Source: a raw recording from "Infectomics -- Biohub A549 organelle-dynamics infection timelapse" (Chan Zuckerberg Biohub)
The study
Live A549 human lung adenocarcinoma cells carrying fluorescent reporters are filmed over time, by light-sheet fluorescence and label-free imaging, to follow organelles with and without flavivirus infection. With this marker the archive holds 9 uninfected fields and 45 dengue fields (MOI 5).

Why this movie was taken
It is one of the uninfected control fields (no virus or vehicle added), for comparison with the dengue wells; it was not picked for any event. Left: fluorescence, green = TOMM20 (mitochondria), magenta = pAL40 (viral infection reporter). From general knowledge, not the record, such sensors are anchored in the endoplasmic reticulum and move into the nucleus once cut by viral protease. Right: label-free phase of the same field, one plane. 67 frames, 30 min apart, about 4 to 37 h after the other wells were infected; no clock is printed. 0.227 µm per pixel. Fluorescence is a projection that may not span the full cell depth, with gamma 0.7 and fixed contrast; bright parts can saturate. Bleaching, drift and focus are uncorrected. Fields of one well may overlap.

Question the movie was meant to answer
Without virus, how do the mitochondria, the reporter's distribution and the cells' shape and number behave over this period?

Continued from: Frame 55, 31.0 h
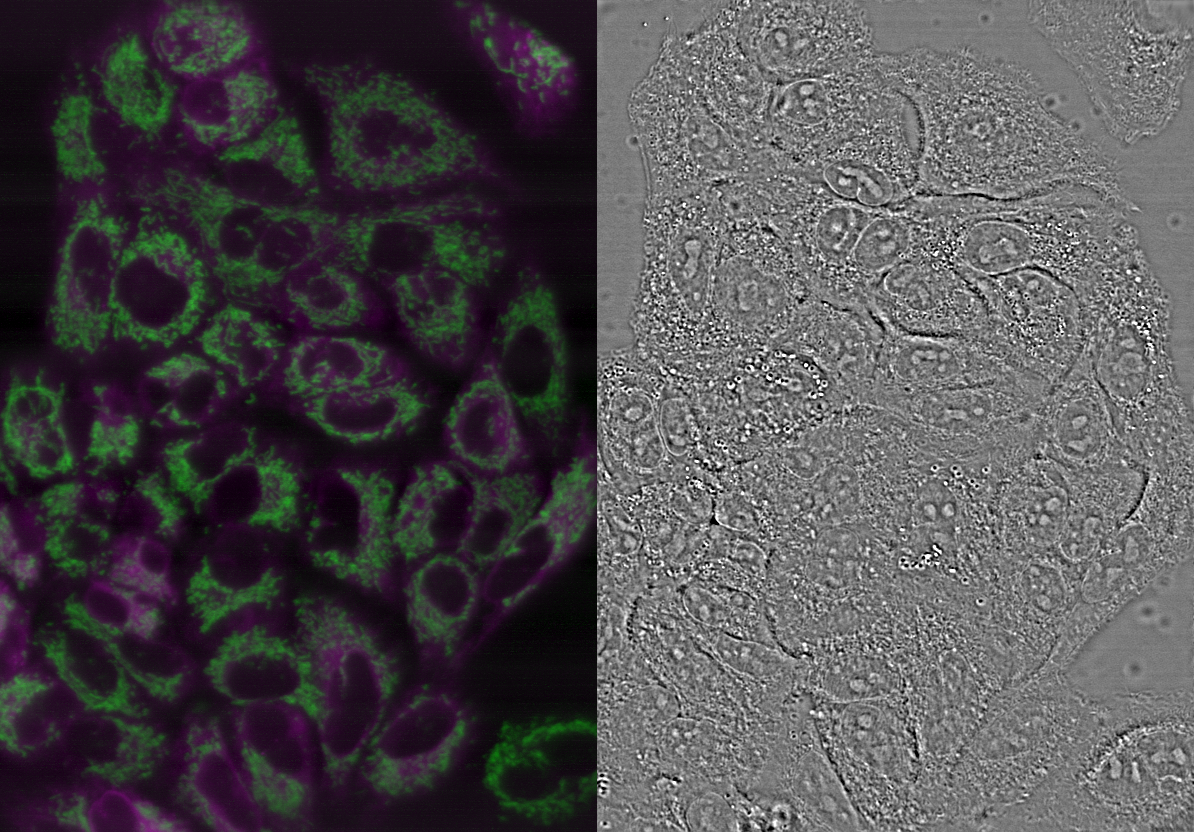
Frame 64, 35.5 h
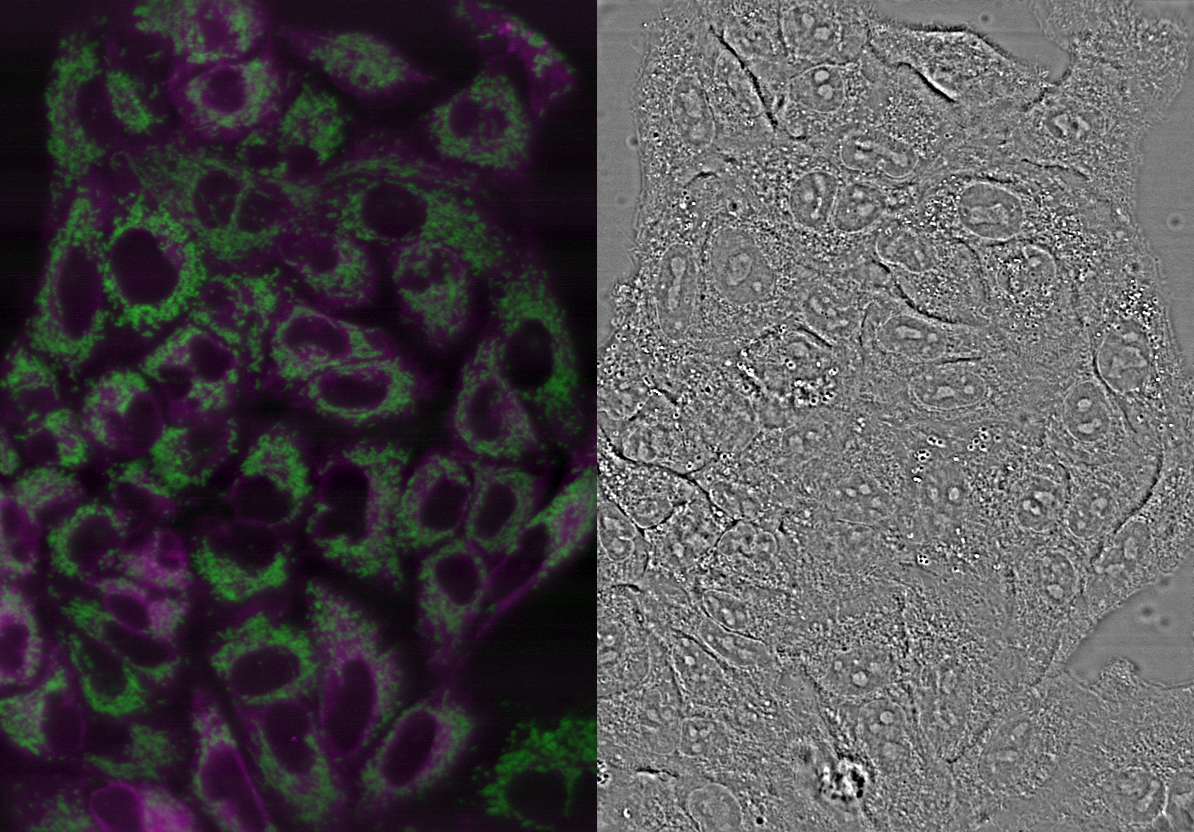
The lull ends with three divisions. The upper-margin cell is one of them, so its earlier vacuole-like inclusion did not prevent it from cycling. Flat at 31.0 h, it draws in its borders by 31.5 h and is two refractile bodies by 32.0 h. Both are spreading by 32.5 h, and by 35.0–35.5 h the right-hand daughter meets the formerly isolated upper-right cell, narrowing the gap the mother's rounding had reopened. Its mitochondria expand from a compact patch mixed with reporter into a ring around a dark nucleus, again arguing that mixing during division is not cleavage.

A left-edge cell is a refractile sphere at 33.5 h and two daughters by 34.0 h, each with its own mitochondrial ring. At the top left, a cell with dense mitochondria rounds between its neighbours by 34.0 h, its network loosening around a dark centre. It is a constricted, probably furrowing body at 34.5 h and two cells by 35.0 h.

The vesicle-rich cell left of centre becomes sharply circular by 34.0 h, then loosens by 35.5 h without clearly splitting, so this was probably compaction. The lower-edge refractile body moves further into view, probably as debris or a dead cell over the sheet. Tubular networks and mostly reporter-free nuclei persist.

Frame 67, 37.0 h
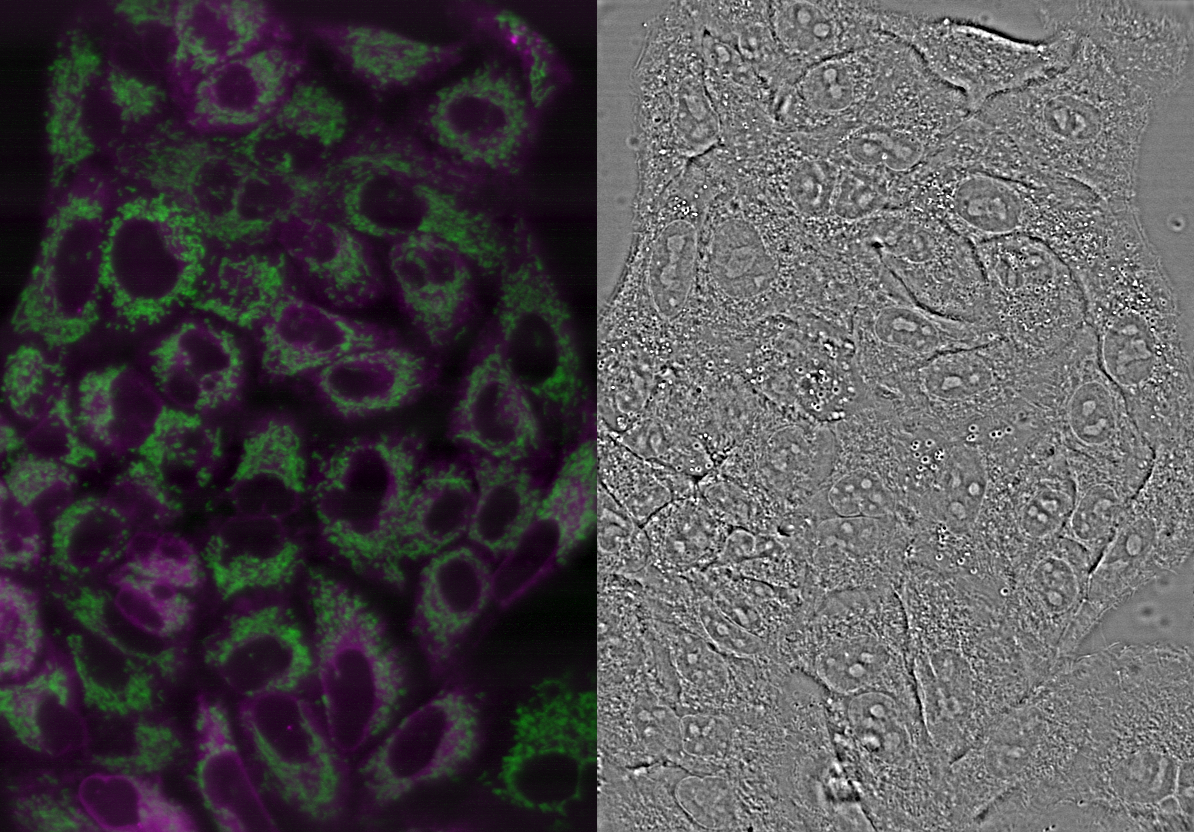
The sheet spends its last 90 minutes remodelling, with no clear new division. On the crowded left, phase-sharp borders draw into a star-shaped meeting point by 36.0 h and keep it to the end, probably where several margins overlap or pull on one another. Next to it, one cell's mitochondrial cap opens around a dark nucleus. The vesicle-rich cell keeps loosening and its mitochondria form a ring, supporting compaction rather than mitosis. At lower right, the ruffled margin flattens into a smooth lamella, while the top notch narrows beneath a taut, refractile edge.

The reporter still outlines several nuclei as thin rims without filling them, fitting uncut sensor in the ER and the nuclear envelope continuous with it; brightly expressing cells show the same exclusion.

Over the 33 h, this uninfected field therefore gained cells through repeated division and filled gaps, its bare substrate falling from about 30% of the view to 5–7%. Mitochondria mostly stayed tubular, with brief fragmentation in mitosis, and lasting nuclear reporter never became evident.

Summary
A549 cells form a cohesive epithelial sheet that grows by division and by spreading, probably through actin-driven lamellae. At 4 h bare substrate covered about 30% of the view; by 37 h it was 5–7%, and visible nuclei rose from roughly 30 to 50 (counted by eye). The internal hole shrank steadily from 5 h and closed by 11 h. The lower-right slit sealed by 26.5 h.

About twenty-one divisions were seen or inferred, some partly out of view. They became frequent after 14 h, paused at 26.5–31 h and resumed near 32 h. Cells rounded, split and began respreading within about 0.5–1.5 h, rejoining the sheet soon afterwards.

Mitochondria shifted between caps, crescents and rings as cells moved, probably along microtubules. In some mitotic cells they broke into short pieces (13.5 and 15 h), and the daughters regained perinuclear networks.

The pAL40 sensor mixed with mitochondria in rounded cells, but most interphase nuclei excluded it throughout. Thin nuclear rims, visible early in some cells and clearer later as puncta faded, fit an ER and nuclear-envelope pool.

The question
The movie largely answers this for one field. Cell behaviour is clear: flat cells around open gaps at 4.0 h become a crowded, nearly continuous sheet by 37.0 h, with division at 6.0–6.5 h and repeatedly afterwards. Mitochondria remain perinuclear and largely tubular at 4.0, 13.0 and 22.0 h. By 37.0 h they look dimmer and grainier. The TOMM20 signal falls to about half or less, and it also falls in another field of this well and in a dengue field, so bleaching is likely; mild late fragmentation is not excluded.

The reporter stays mainly outside nuclei at all these times. In one dengue field from another well, it filled several nuclei by 13 h and most by 19 h, so the sensor does respond and its absence from nuclei here is informative. Faint haze over some nuclei in reporter-rich cells is probably overlap, but projection prevents proof. Without cell tracking across wells, one field cannot set a control average.

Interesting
1. Reporter puncta are abundant at 4.0 h, about half as many at 13.0 h and few by 22 h, while the diffuse signal stays nearly level. A similar loss occurs in the other uninfected field, more slowly, and in the dengue field. The sensor may leave Golgi or endolysosomal pools as cells settle, or puncta may bleach while new sensor refills the ER. The change is clear, its cause uncertain. Co-label ER, Golgi and lysosomes, and compare reduced light exposure.

2. Some cells probably hold two nuclei: the cell beneath the upper-margin cell (13.0, 18.5 h) and the lower-right cell (13.0, 22.0 h). In the first, the two nuclei appear to slide together at about 5.5–9 h and then share one mitochondrial ring, with no mitosis there. An already binucleate cell, fusion or close overlap could explain this. Confidence is moderate. Membrane and DNA labels with volumetric tracking would test it and show whether such cells divide.

3. The upper-margin cell's vacuole-like body repeatedly displaced mitochondria, cleared by 24 h and preceded division near 32 h. The cell may have digested engulfed debris. Reversible displacement is well supported, digestion a guess. LysoTracker, labelled debris and bafilomycin, which blocks lysosomal acidification, could test it.

